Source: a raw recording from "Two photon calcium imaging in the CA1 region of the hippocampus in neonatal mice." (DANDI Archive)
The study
The authors image hippocampal area CA1 by two-photon microscopy in unanaesthetised, head-fixed mouse pups aged 5 to 12 days, usually recording spontaneous movements too. They ask how the activity of pyramidal cells and inhibitory interneurons relates to the pup's own movements, and whether this changes with age.

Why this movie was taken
It is one of many spontaneous-activity recordings, not chosen for its content, and may be uneventful. Wild-type (SWISS) pup, postnatal day 9, CA1 pyramidal cell layer. GCaMP6s, from a virus injected into the ventricle at P0, is in both pyramidal cells and interneurons; no marker separates them. One grey panel: brighter means higher calcium. No stimulus is given. Recorded movements: twitches at 7.9, 19.2, 27.5 and 38.0 s; long movement at 54.4-59.5 s. The pup itself is not shown. The clip is an excerpt (raw frames 8535-9044 of 12500), 0 to 59.48 s, 170 frames about 0.35 s apart, each averaging 3 raw frames. Pixels are nominally 1 µm after 2x enlargement. Motion-corrected by the authors, edges trimmed, lightly smoothed, fixed contrast, gamma 0.8; bleaching uncorrected. Body movements can shift the focal plane, so a brightness change need not be calcium. The picture may be rotated or mirrored.

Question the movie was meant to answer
Which cells change in calcium signal, when, and is there any relation to the recorded movements?

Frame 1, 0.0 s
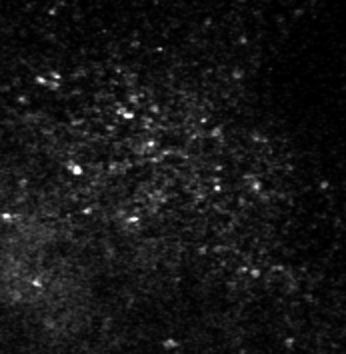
The pup's CA1 is only sparsely active in this first frame, with no recorded movement until 7.9 s. Only a few scattered cells or cell parts have strong GCaMP6s signal, while most of the pyramidal layer is dim and grainy. A single frame cannot tell whether the bright spots are firing, still clearing calcium from earlier spikes, or simply rich in indicator. Some are smaller than a soma and may be processes or cells clipped by the focal plane. The darker margins may hold fewer labelled cells or lie outside the layer.

Pyramidal cells are CA1's excitatory output, and local interneurons restrain them with GABA. Spikes open voltage-gated calcium channels; GCaMP6s binds the incoming calcium and brightens, then fades over a second or more, so closely spaced spikes blur together. In young rodents, twitches are thought to send sensory feedback that reaches hippocampus, probably through somatosensory and entorhinal cortex, and to trigger early sharp waves and bursts of CA1 firing (PMC10217913). Other work places a change near day 9, as inhibition around pyramidal somata strengthens and movement stops recruiting the network. This pup sits at that transition, so the test is whether cells brighten together after twitches, fall quiet, or ignore them.

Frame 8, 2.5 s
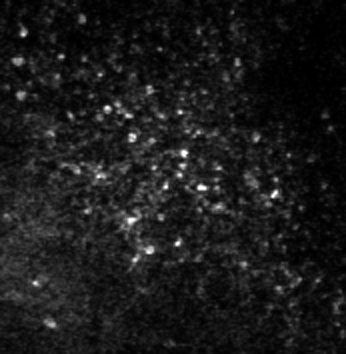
CA1 raises a spontaneous, staggered wave of activity over about two seconds while the pup makes no recorded movement. The first additions are a few cells by 0.7 s; most join between 1.4 and 2.5 s, scattered across the layer with no clear travelling front. This fits neurons firing in loose succession, probably driven by local recurrent or entorhinal input, and shows that a recorded twitch is not needed.

Meanwhile several initially bright cells dim, one near the layer's edge gradually and another only after 1.8 s, so their early brightness was not just heavy indicator loading. One cell brightens along with fine processes around its soma, suggesting calcium rose in its dendrites too; that does not identify it as an interneuron.

Several spots keep their positions while neighbours change, which argues against a sideways shift. The near-simultaneous appearance of some cells at 1.8 s could still include a small focus change.

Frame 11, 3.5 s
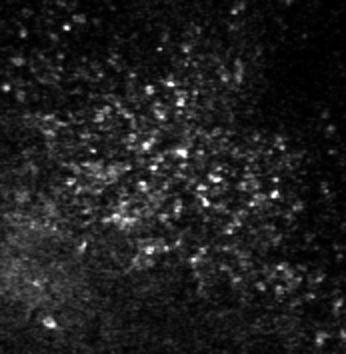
CA1's spontaneous wave keeps widening, with new cells joining faster than earlier ones drop out, still more than four seconds before the first recorded twitch. About a third more sites are active at 3.5 s than at 2.5 s. In the middle of the layer, several cells begin to brighten at 2.8 s and strengthen by 3.2 s, while others become bright only at 3.5 s. This spread favours loosely timed firing over one synchronous burst.

Meanwhile, several earlier participants fade over two or three frames, including one central cell that is still bright at 2.8 s. That pace is compatible with GCaMP6s releasing calcium after spiking slows. A few neighbours stay bright, perhaps through renewed spikes or slow clearance. Haze also strengthens around one cluster of cells, possibly from calcium in dendrites and axons or from cells out of focus.

Some fading cells lie beside newly bright ones, but the layer's fine texture stays in register, so the exchange is unlikely to come from a change in depth.

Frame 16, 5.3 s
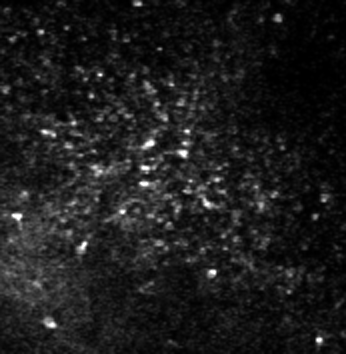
CA1's spontaneous wave crests near 3.9 to 4.6 s and then eases only slightly, still more than two seconds before the first recorded twitch. Active sites fall by about a sixth between 4.6 and 5.3 s as new cells join less often. Many cells across the layer dim over several frames, including a cluster near its edge that is mostly faint by 4.6 s. This partial loss fits less spiking in those cells while calcium is pumped out and GCaMP6s releases it. Whether inhibition, weaker excitatory drive or both slowed recruitment cannot be seen.

A few cells run on their own schedule. An elongated cell brightens with an attached process by 3.9 s and stays bright; a cell near the edge of the field, also with a short process, appears sharply at 4.6 s, and two well-separated cells follow at 4.9 s. Such abrupt starts probably reflect brief spike bursts. Their isolation and visible processes could suit interneurons, but do not identify them.

A central group stays bright while neighbours fade, so a uniform dimming is unlikely.

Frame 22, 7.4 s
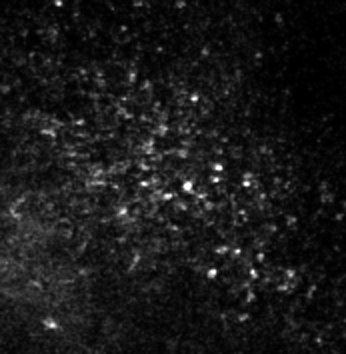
CA1 gathers strength again: a second group of cells becomes active and brings the layer almost back to the level of the first wave before it fades. One central cell brightens sharply at 5.6 s. Many others join at 6.0 s and more follow to 6.7 s, including a loose cluster toward one margin that had been nearly silent. One central soma builds over several frames and stays bright to 7.4 s, probably through repeated spikes whose calcium signals add up.

The earlier central group and the two cells with short processes dim over the same period, so participation shifts rather than simply adding up. Neighbouring recruits may share an input. The staggered onsets and a steadily bright cell beside the cluster argue against a tilt in focus.

All these onsets precede the 7.9 s twitch, so feedback from it cannot have caused them. By 7.4 s almost no new cells join and many are fading, so this group also begins to shut down before the pup moves.

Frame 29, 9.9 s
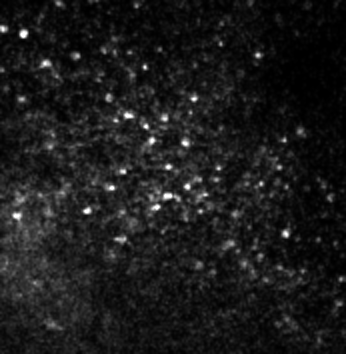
CA1 first quiets through the 7.9 s twitch, then recruits a new, widely scattered set of cells about one to two seconds after it. The group active before the twitch, including the cluster near one margin, keeps fading from 7.4 to 8.4 s with no jump at the twitch, as expected if calcium clears after spiking slows. One cell is gaining signal by 8.4 s, a few more are bright by 9.2 s, and recruitment accelerates through 9.5 s to 9.9 s, when many compact somata are bright across the layer.

Twitch feedback could have helped start this, perhaps through a slowly building network burst. But most onsets come late for a direct sensory response, even allowing for GCaMP6s rise time, and a comparable wave arose earlier without a twitch, so coincidence remains possible.

The central soma dims while a neighbour brightens in place, which argues against a field-wide change, though a focus shift could add to some appearances.

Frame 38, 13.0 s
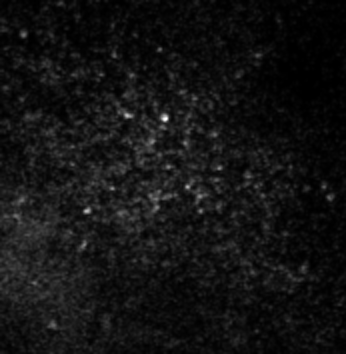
CA1's post-twitch burst ends and the layer falls quiet, with few new cells replacing those that fade. Most cells bright at 9.9 s dim in place between 10.6 and 12.0 s, and by 13.0 s only a handful stand out. Their parallel, gradual fading fits a brief shared burst followed by calcium clearance and GCaMP6s unbinding, unlike the first wave, which passed to new cells. Spent synaptic drive, potassium currents that follow spiking, or GABAergic inhibition could each have stopped the firing; the movie cannot separate them.

A few cells depart from this decline. One in the middle of the layer gains strength by 10.6 s and then fades; another, already active, brightens at 10.9 s and stays bright past 12.0 s, probably through extra spikes. A short, process-like structure appears at 12.0 s. The lasting bright cell and stable positions argue against focus loss alone, though a small depth change could add to the dimming. No movement accompanies this quieting.

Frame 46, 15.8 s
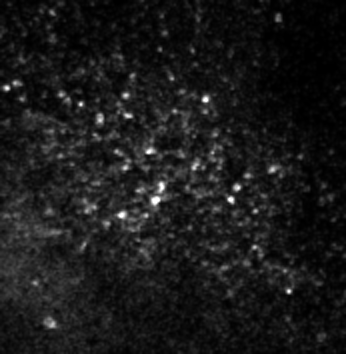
CA1 starts another network burst out of the lull, with no recorded movement: the last twitch was over five seconds before its onset and the next is not due until 19.2 s. The layer is nearly silent until 13.4 s. At 14.1 s the short process-like structure brightens sharply, along with one separate cell; both then fade as others join. Recruitment spreads from 14.4 s and is broad by 14.8 s, and a neighbouring central pair keeps strengthening to 15.8 s, when more cells appear around it.

This build-up over more than a second suggests excitation recruiting cells progressively, with repeated spikes adding calcium in the pair. The early pair of events need not have triggered it. A spontaneous burst this widespread weakens the case that the 7.9 s twitch caused the earlier one; CA1 may simply burst every several seconds.

One cell stays similarly bright and in place throughout, and onsets are staggered, so a focus shift alone is unlikely.

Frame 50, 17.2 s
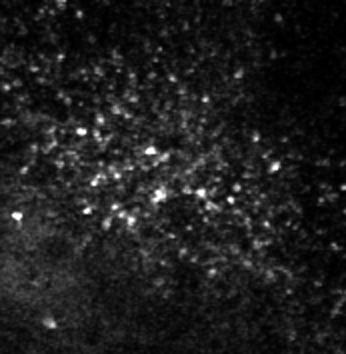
CA1's spontaneous burst widens instead of ending, two seconds before the 19.2 s twitch, so feedback from that twitch cannot be the cause. Cells join at a fairly even rate, about 15 to 18 new sites in each frame from 16.2 to 17.2 s, scattered across the layer. One near the layer's edge, with a short process, brightens within a frame or so at 16.5 s and remains bright to 17.2 s. Steady, scattered recruitment suggests sustained excitation picking up cells one after another more than a single synchronous volley; the lasting signals fit repeated spikes or slow GCaMP6s decay.

Several cells bright at 15.8 s dim over the next few frames, but joiners outnumber them. More than three seconds of overlapping recruitment makes this closer to the rolling first wave than to the brief burst at 9.9 s.

In the central pair, signal fills the gap between the two somata by 16.2 s, then becomes a compact cluster, probably through a neighbour or dendrites joining in. Cells that stay put and similarly bright argue against drift explaining the wider recruitment.

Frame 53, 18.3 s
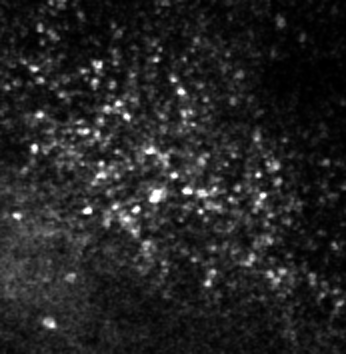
CA1's spontaneous burst reaches its broadest participation so far, still about a second before the 19.2 s twitch. Between 17.2 and 18.3 s the active sites grow by about a third, as several separate cells brighten at 17.6 s, a central trio and others strengthen by 17.9 s, and more somata stand out by 18.3 s. The new cells are scattered over the whole layer in every frame, with no order in space, so nothing here shows activity spreading as a front. Broad excitatory input, amplified by local connections, would probably give this pattern.

Several cells that joined at 16.5 s, including the one with a short process near the edge, are already dimming, as expected if their spiking has slowed while others start. The central cluster resolves into two bright parts at 17.9 s, then brightens as one mass, probably through renewed spiking in adjoining cells.

Steady landmarks argue against focal drift as the main cause. The coming twitch will meet an already active network, making any response harder to isolate.

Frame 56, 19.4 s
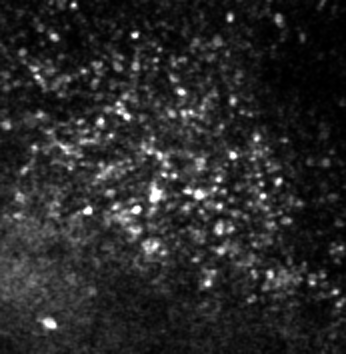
CA1's spontaneous burst reaches its greatest extent yet just as the 19.2 s twitch arrives, so almost all of this activity was under way before any feedback from that movement could act. By 18.7 to 19.0 s, several separate cells in formerly quieter parts of the layer brighten, and a soma beside the central cluster strengthens. At 19.0 s nearly a quarter of the sites seen active anywhere in the movie are lit together. The central cluster itself lengthens by 19.0 s, probably as an adjoining cell or process joins.

Only the step from 19.0 to 19.4 s could include a twitch response. In it, one central cell jumps from a dim haze to strong signal, and two groups of cells that were already building grow brighter. But fewer than half as many cells join in this step as in the one before, so the twitch brings no added recruitment at once. The burst may be saturating, or inhibition may be catching up; the movie cannot separate these.

Several cells toward one side fade from 18.7 s on as others join, continuing the turnover. Landmarks and the layer's fine texture stay in place across the twitch, so focus did not visibly move.

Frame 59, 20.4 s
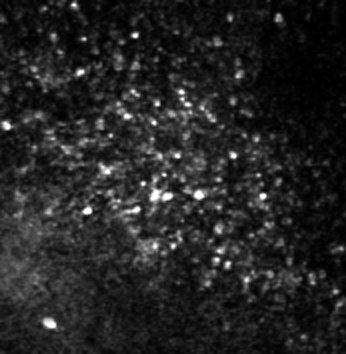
CA1's long spontaneous burst starts to wane in the second after the 19.2 s twitch, with no joint surge of the kind strong sensory feedback should produce. Many participants across the layer dim gradually from 19.7 to 20.4 s, as expected when spiking slows and calcium clears. Twitch-recruited inhibition could contribute, but some cells were already fading at 18.7 s, so the burst may simply be running down.

A few cells still join one by one. A small spot beside the central cluster appears at 19.7 s, a pair toward the layer's edge stands out by 20.1 s, and at 20.4 s a soma touching the central cluster jumps from faint to strong, probably with a brief spike burst. Such staggered onsets resemble the turnover before the twitch, though a weak response in a few cells cannot be excluded.

Several cells stay bright in place, which argues against focus loss explaining all the dimming.

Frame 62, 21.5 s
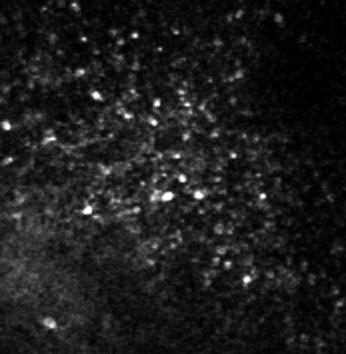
CA1's long burst keeps winding down one to two seconds after the 19.2 s twitch, the same delay at which many cells joined after the 7.9 s twitch. This time losses outnumber gains, which further weakens the idea that a twitch reliably triggers a delayed burst. Somata across the layer dim gradually and the haze between them thins, probably as calcium falls in dendrites, axons and out-of-focus cells. One half of the central pair fades from 20.8 s while its neighbour stays bright, so adjoining cells stop separately.

A few cells still start on their own. A soma beside the pair brightens at 20.8 s, and another, farther off, jumps from near-silence at 21.1 s; both remain bright, fitting brief spike bursts. An elongated cell or process brightens over 20.8 to 21.1 s, and a soma toward the far side of the layer strengthens. These scattered onsets look like leftover turnover. Fine processes newly visible at 21.5 s could reflect less haze or a slight depth change.

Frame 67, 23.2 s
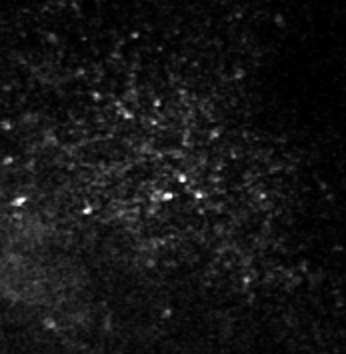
CA1's long burst is now nearly over, and the layer is sinking back toward the quiet state it reached at 13.0 s. Somata across the layer dim together in place from 21.5 to 23.2 s with few replacements, at a pace that fits calcium being pumped out and GCaMP6s releasing it once spiking slows. The cells that outlast the others, including the brighter half of the central pair and the soma that jumped up near 21.1 s, are probably the ones that fired most, so they take longer to clear.

Two cells break this decline. An elongated cell near the edge of the field brightens sharply at 21.8 s and stays bright to 23.2 s, suggesting a spike burst with repeated firing, while an isolated soma in a sparse region emerges only at 22.9 s. A soma above the central pair dims, then partly recovers by 23.2 s, perhaps through another spike or a slight depth change.

No movement is recorded here, so these late events look spontaneous.

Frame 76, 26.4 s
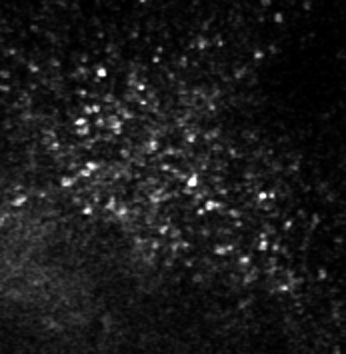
CA1 falls almost silent, then fires another spontaneous network burst, about six seconds after the last twitch and before the one due at 27.5 s. Remnants of the long burst fade through 24.6 s, while the elongated cell near the field's edge stays bright, probably from repeated firing or slow clearance.

By 25.3 s a few cells emerge, including one soma that becomes very bright by 26.0 s and a tapered cell with what may be a proximal dendrite. Many somata then join across the layer by 26.0 s, including a local cluster, and more follow by 26.4 s. This climb looks faster than the build-up near 14 s, suggesting strong shared input amplified by recurrent excitation; sparse early firing may have helped, but need not have triggered it.

The elongated cell dims as others brighten, and a persistent soma holds its place, so a focus change alone is unlikely. Like the 19.2 s twitch, the next may meet an already active network.

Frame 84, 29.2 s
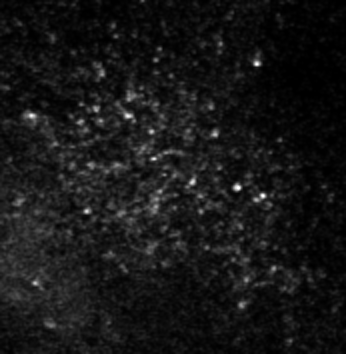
CA1's burst peaks around the 27.5 s twitch and then collapses, so for the second time running a twitch lands on an already active network. Recruitment is still growing at 26.7 s. By 27.5 s a central cluster has strengthened and several separate somata stand out, including one toward each side of the layer. They are already bright as the twitch is recorded, leaving too little time for its feedback to explain them.

Afterwards losses dominate. Most participants fade in place from 27.8 to 29.2 s, as spiking slows and calcium clears. Twitch-recruited inhibition could have hastened this, but a burst ending by itself would look the same.

A few cells differ: one near the sparse margin strengthens at 27.8 s and stays bright, and an isolated cell with short processes stands out by 28.2 s. These could be weak twitch responses or ordinary turnover. A thin, curved process sharpens by 29.2 s, through local calcium entry, thinning haze or a small depth change; persistent somata argue against a large shift.

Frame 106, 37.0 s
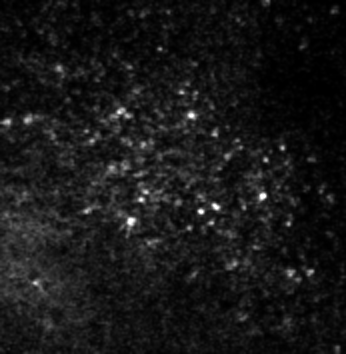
CA1 falls into its longest lull so far, then fires another widespread burst about a second before the 38.0 s twitch. Remnants of the last burst fade by 33.1 s, and the layer stays nearly silent to 35.5 s. Low excitatory drive, slow recovery after the burst or lingering inhibition could hold it there; silence more than five seconds after the 27.5 s twitch is hard to credit to that movement alone.

A few cells act alone. One soma strengthens by 33.1 s and stays bright to 35.5 s, probably through repeated spikes, then dims as the network ignites. Between 35.5 and 37.0 s many scattered somata brighten, including one with short processes, suggesting strong shared input amplified by recurrent excitation.

One soma stays visible throughout while its neighbour lights up, arguing against focus change as the main cause. Bursts have now preceded three twitches in a row, perhaps through a shared upstream drive or brain state, but bursts this frequent could also do so by chance.

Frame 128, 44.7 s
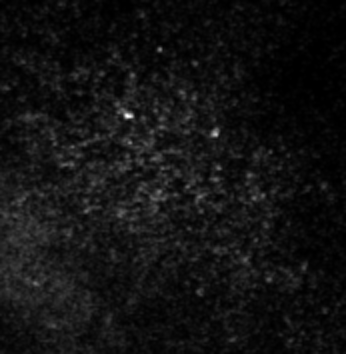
CA1's burst peaks just before the 38.0 s twitch, stops recruiting as the twitch occurs, and then runs down into another lull. A row of somata and a central cell brighten by 37.3 to 37.7 s, so their onsets precede the twitch and cannot be a response to it. By 38.4 s scarcely any new cells join, and several earlier participants are dimming. Inhibition recruited by the twitch could help end the burst, but a burst already at its peak would also decline by itself.

One exception is a soma, already visible before the twitch, that roughly doubles its signal between 37.7 and 38.7 s. Most of the row fades by 39.4 s, while the central cell's neighbour brightens and outlasts it. One soma toward the layer's margin is also bright by then, and by 40.8 s a few others nearby and one isolated cell have joined. Nearly three seconds after the twitch, this slow trickle looks more like residual network activity than direct sensory feedback.

By 44.7 s few cells stand out. The soma that rose around the twitch has stayed bright in place since 38.4 s, too long for a single brief burst, so it probably keeps firing or clears calcium poorly. Its stability argues against focus loss as the cause of the quieting; spent excitation or inhibition could be responsible.

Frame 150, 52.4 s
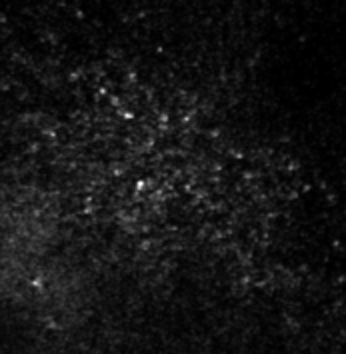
CA1 stays nearly silent until 48.6 s, its longest lull so far by a small margin, then fires the weakest of its network bursts by 50.0 s. That is over ten seconds after the last twitch and more than four before the long movement, so twitch feedback is an unlikely trigger. During the lull only isolated cells act: a pair of small spots brightens by 46.1 s and slowly fades, a short process-like structure lights up briefly near 48 s, then one soma at 48.6 s.

By 50.0 s scattered somata are bright, including some near the sparse margin, again suggesting shared input amplified by recurrent excitation. Only about half as many sites are active together as in the previous burst, and a quarter as many as at 19.0 s, so the shared drive or the local amplification was probably weaker. Most of the brightest fade by 52.4 s, while a central soma newly stands out and two cells join in turn beside the soma bright since 38.4 s. That soma dims only slightly, so its long signal may partly reflect heavy indicator loading or poor calcium handling; its fixed position argues against focus loss.

The burst has ebbed but not ended two seconds before the movement, so this interval does not settle whether bursts lead into movements.

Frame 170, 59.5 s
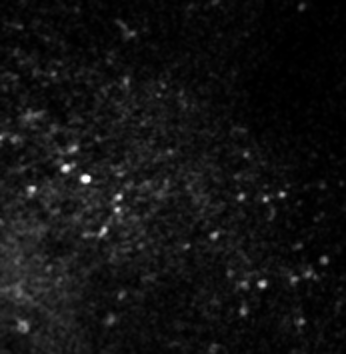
CA1 rekindles its burst about two seconds before the long movement starts at 54.4 s. Cells join steadily from 52.8 s; by 53.5 s one soma has become very bright and a central cluster has strengthened, and by 54.9 s many somata are active across the layer. The last step of this widening could include movement feedback, but it extends recruitment already under way.

As movement continues, the view itself changes. From about 55.6 s the layer's fine resting texture, which had stayed recognisable through every burst and twitch, is progressively lost and does not return. Cells that had been steady for nearly the whole recording flicker off and on between neighbouring frames, far too fast for GCaMP6s, and vanish by 58.4 s. At 58.1 s some lost cells flash back for a single frame. The moving pup has therefore probably pushed the focal plane to another depth.

The different set that appears, a group near the sparse margin by 57.0 s and two very bright somata between 57.0 and 58.4 s, lasting to 59.5 s, may simply be cells of that new plane. Neither their appearance nor the loss of the earlier cells can be read as firing or silence. Overall, CA1 bursts with or without movement, and no recorded movement clearly triggers one.

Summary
CA1 pyramidal cells excite one another and are restrained by GABAergic interneurons. Spikes let in calcium, which GCaMP6s reports with a slow decay. In this day-9 pup, sparse firing is punctuated by network bursts separated by lulls. A rolling wave crests near 4 s and, after a slight dip, a second group almost as large is active near 6 s and fading before the 7.9 s twitch. A brief, widespread burst peaks near 10 s and is gone by 13.0 s. The longest burst starts near 14 s, grows steadily to its peak as the 19.2 s twitch occurs, with nearly a quarter of detected sites active together, and wanes by 23.2 s. Bursts peaking near 27.5 and 38 s follow, then a weak one at 50 s that revives from 52.8 s. New cells appear scattered, with no travelling front, which suggests shared synaptic input amplified by local excitation; they then fade in place as calcium clears. From about 55.6 s the long movement appears to push the focal plane to another depth, so activity there cannot be followed. Whether inhibition ends the bursts cannot be seen.

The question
The movie answers partly. Many scattered cells change, in bursts near 1-8, 9-12, 14-23, 25-30, 36-39 (with a trickle to 43) and 49-55 s. No movement clearly triggers one. Bursts at 2.5, 14.8 and 50.0 s come without a nearby movement, and those around 19.2, 27.5, 38.0 and 54.4 s were building before the movement. Only the 9.9 s burst follows a twitch out of relative quiet, and recruitment starts 1.3 s late; in another day-9 pup of the same study new onsets peak 0.6-0.8 s after twitches, and in younger rats skin stimulation evokes sharp waves after about 0.2 s (PMC10217913). Three of four twitches fall near a burst's peak, and recruitment nearly stops 0.4 to 1.6 s later. Twitches placed at random match this in only about 2-3% of draws, which would suit movement-recruited inhibition or a shared drive, but four twitches, tested after seeing the pattern, are too few, and bursts also end without movement. The focal plane is stable through the twitches but not the long movement. Cell types are unlabelled.

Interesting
1. Successive bursts share members no more often than chance: of 545 sites that become active, most join one or two bursts, and overlaps between bursts are close to those of shuffled membership. So these bursts look like largely independent draws from the layer more than fixed assemblies. Moderately sure; sites are not segmented cells, and one minute is short. Repeat with single-cell traces over the full recording.

2. Bursts become rarer and weaker: lulls of more than five seconds follow the bursts of 25-30 and 36-43 s, and peak participation falls from 129 sites to 91, 60 and 31. Resting brightness falls only a few percent, so bleaching does not explain it. Synaptic depletion, potassium currents or lingering inhibition could set a recovery time, or the pup's state could change. Low confidence with so few bursts. Test whether burst size predicts the next interval, then weaken GABA-A inhibition locally.

3. An elongated cell in the hazy region beside the dense layer is very bright from about 3 to 7 s and again from 17 to 21 s, yet stays dim in the bursts near 27 and 38 s. It follows the two most prolonged episodes, not every large burst. If it lies outside the pyramidal layer, it could be an interneuron that needs sustained drive. Low confidence. Repeat with a GAD67 or Gad2-Cre marker and a depth stack.

